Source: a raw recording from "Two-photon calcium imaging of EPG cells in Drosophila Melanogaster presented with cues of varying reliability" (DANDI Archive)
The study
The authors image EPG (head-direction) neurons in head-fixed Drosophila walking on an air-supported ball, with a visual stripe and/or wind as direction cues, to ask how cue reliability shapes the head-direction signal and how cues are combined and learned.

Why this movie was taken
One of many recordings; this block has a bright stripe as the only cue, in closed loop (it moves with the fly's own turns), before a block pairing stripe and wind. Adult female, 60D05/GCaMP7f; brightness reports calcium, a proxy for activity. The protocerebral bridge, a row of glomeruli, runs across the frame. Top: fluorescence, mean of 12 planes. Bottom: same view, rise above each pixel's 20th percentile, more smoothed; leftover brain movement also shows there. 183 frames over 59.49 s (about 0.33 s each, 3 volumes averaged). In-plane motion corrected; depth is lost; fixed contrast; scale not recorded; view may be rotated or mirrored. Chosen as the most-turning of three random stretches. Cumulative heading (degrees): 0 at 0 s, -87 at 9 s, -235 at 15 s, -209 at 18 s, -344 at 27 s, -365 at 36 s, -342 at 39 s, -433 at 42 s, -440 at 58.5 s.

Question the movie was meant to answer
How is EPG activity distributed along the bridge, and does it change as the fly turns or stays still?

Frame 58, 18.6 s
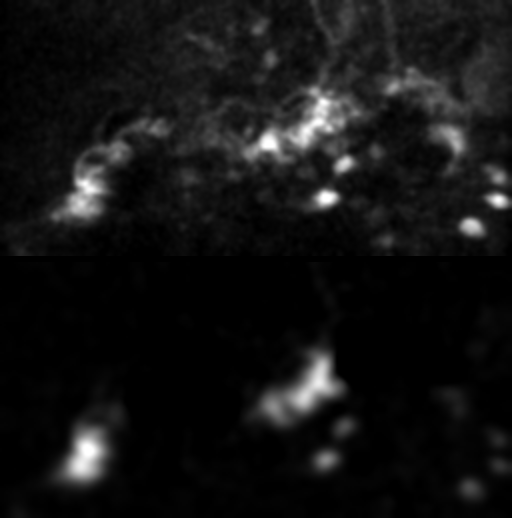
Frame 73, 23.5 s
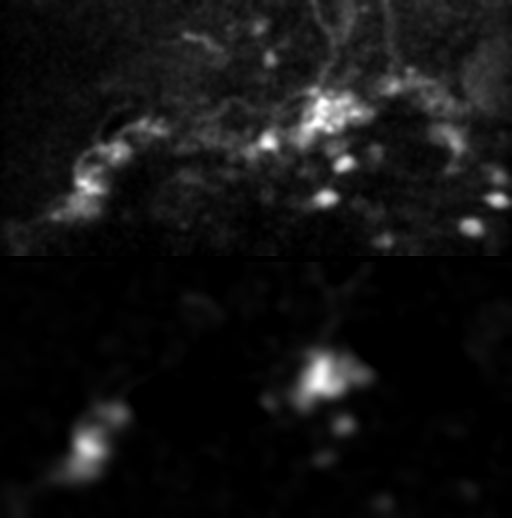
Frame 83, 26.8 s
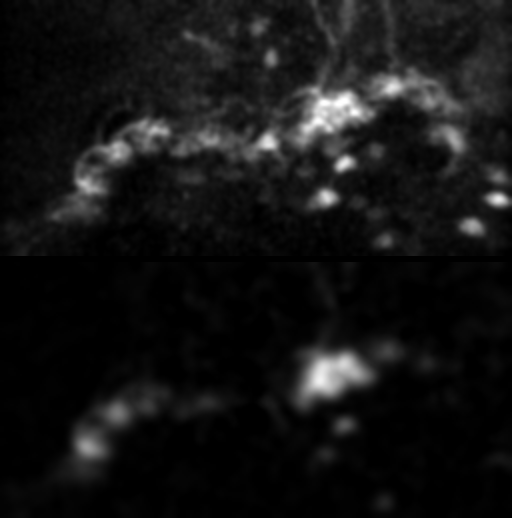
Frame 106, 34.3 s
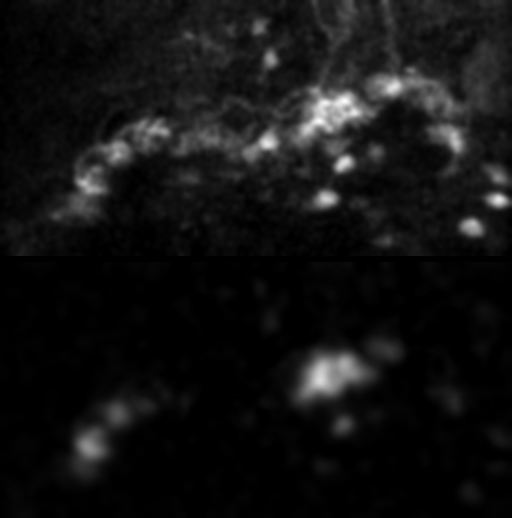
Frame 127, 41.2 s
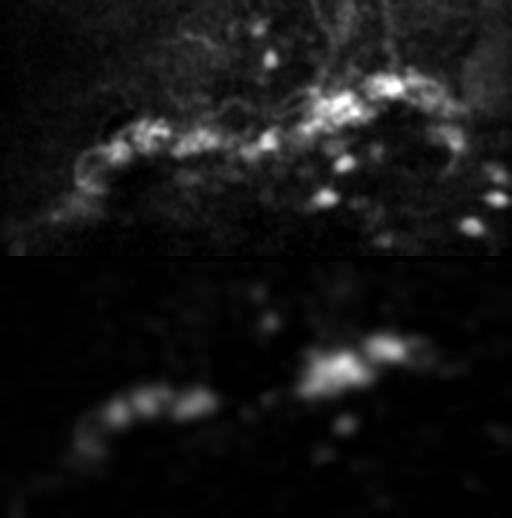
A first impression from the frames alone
The weak spread near 30 s has its own faint peaks, at a matched position in both halves and where the bump later settles. Seen: at 27.1-30.4 s the weak activity does not simply fall off with distance from the bump. In one half a far outer group is at least as bright as the glomerulus nearest the bump at 27.1 s. In the other half a mid-inner glomerulus is brighter than those between it and the outer copy. These two places are the pair occupied together at 6-9 s and again after 42 s. By 32.0 s the glomerulus next to the bump is the brightest of the spread, and by 34.0 s little is left. Established: EPG activity is normally held to one bump by broad inhibition. Inference: a faint second heading state may have appeared during low turning, 10 s before the fly turned to that heading. It could be a residual memory of a familiar heading, a visual input with a second lobe, or a failed transition. Loosened inhibition alone should give a more even spread. Depth movement and unequal glomerular brightness remain serious alternatives.

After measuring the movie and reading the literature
Faint second compass peaks vanish after brightness correction
In one pause, weak activity did spread along a fly's compass map in both brain halves, but once each compartment's own brightness was accounted for there were no matched second peaks, so a hidden second heading is not shown, although whether the spread was an even rise or a broad one-sided tail is not settled.

The fly compass holds one hill of activity, copied in each half of the protocerebral bridge. The first reader saw weak activity near 30 s with its own peaks at a matched place in both halves, where the hill later settled, and suggested a faint second heading.

The tests that would settle this cannot all be run: depth is lost, there is no calcium-insensitive channel, heading is sampled every 1.5 s, and there is one event in one fly.

The spread itself is real. It appears in both halves from about 26 to 32.5 s, and matched zones fluctuate together (r=0.92; 0.84 for frame differences), which off-bridge structures do not follow frame by frame. Some cell-body levels do correlate with it, so depth motion or the 12-plane average could contribute.

The matched peaks do not survive brightness correction. In raw signal the far glomeruli match the nearer one on the left at 27.1 s and are dimmer on the right. They also have the largest range of the off-bump glomeruli. Scaled to their own range, the far pair exceeds the nearer glomerulus in 0 of 16 frames in either half. The small dip before the far glomerulus is seen in 14 of 16 frames on the right, 0 of 16 on the left, and so never in both. This meets the reader's refutation criterion for matched peaks.

What the spread is remains open. Compared with 33.3-37.5 s, when the hill sat in the same place, it is a nearly even lift of 0.088 with a second-hill share of 0.012. This depends on the comparison: five other references give a second-hill share of 0.06-0.31, and once a shift of the hill is allowed, two of five references favour an even lift and three are near ties. A wider or wobbling hill explains these too. Two other epochs with raised off-hill signal were not even but weighted to the previous heading. Loosened inhibition is untested.

Other movies do not help much. The same fly's later movie has matched secondary peaks in 1 of 113 still frames, with a detector that found 110 of 113 injected ones; elsewhere, including the main movie, the detector is too insensitive, and hits in two weak-signal movies were not followed up.

The source paper fits one peak plus constant and reports width and amplitude changing with cue quality; related work shows amplitude varying with turning speed, and a model in which rapid excursions broaden the averaged hill. I found no report of this exact transient. It is best treated as an ordinary variation in hill shape, seen once.

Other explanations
1. Sustained faint second heading state, not separated by a normalised trough: about 8%. For: raw p4>p3 in both halves; right-half p3 minimum in 14/16 frames; second-bump coefficients 0.06-0.31 with five references. Against: left half shows no trough in any of 16 frames; 0.012 with the position-matched reference.
2. Wider or forward-shifted bump, or sub-second wobble averaged together: about 40%, within the main account. For: p2 rises with p3-p4, p0 falls as p4 rises (difference correlation -0.59); left-right correlation of the second-bump coefficient 0.82; a real transit at 40.6-42.5 s gives 0.35-0.75 on the same measure. Against: p5 and p6 also rise relative to 33.3-37.5 s.
3. Even rise from loosened inhibition: about 35%, within the main account. For: position-matched fit. Against: other references; and two other epochs of raised off-bump signal (4.5-9 and 44-51 s) are not even: relative to 53-59.5 s they are the earlier-heading profile at 0.44 and 0.29 with constants of only 0.02 and 0.03.
4. Residual trace of a familiar heading: about 5%. For: those two epochs do carry a component at the previous heading. Against: the p3-p4 zone was nearly dark at 18-23 s, after that heading had been held.
5. Depth motion or projection: about 10%. Only in-plane motion is corrected and 12 planes are averaged; some cell-body levels correlate with the spread.
6. Frame-wide gain: <3%.

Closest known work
Nearest: PMC12321575 (opened passages), the source paper: bump width and amplitude vary with cue brightness and familiarity, measured per block or in rolling 60 s windows. What is left: one seconds-long spread within a bright-stripe epoch, in one fly.
PMC5440168 (opened passages): EPG bump amplitude, but not half-width, varies with turning speed; its model needs inhibition for a stationary bump. No transient off-bump spread in passages read.
PMC13450861 (opened passages): model in which rapid bump excursions broaden the time-averaged profile while the instantaneous bump is constant; matches rival 2 in kind, but is a model.
PMC9584540 (abstract only): theory of multi-bump ring networks.
PMC4704792: not in the open collection, not used.

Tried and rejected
Tests the claim needs. (a) Matched trough or peak after normalisation: run, 0 of 16 frames in both halves. (b) Decomposition with several references: run; came out against a firm 'uniform lift', which the first version of this report overstated. (c) One- v two-von-Mises fits: median AICc change about +14 against two bumps, but an injected second bump of 0.6 was not detected, so unused. The injection control for the linear decomposition is algebraically trivial; the real transit is the useful control. (d) Forward prediction from the one-bump fit: residuals anti-correlated between halves (-0.84), a misfit near the bump, unused. (e) Matched-peak search in all movies: poor sensitivity outside the same fly's later movie. (f) Stillness v floor: r=-0.09 in the main movie, 0.08-0.62 with turning speed elsewhere, so a stillness cause is not supported. NOT RUNNABLE: depth correction, calcium-insensitive reference, ellipsoid-body imaging, heading between the 1.5 s samples, and prediction of the next heading over many epochs.

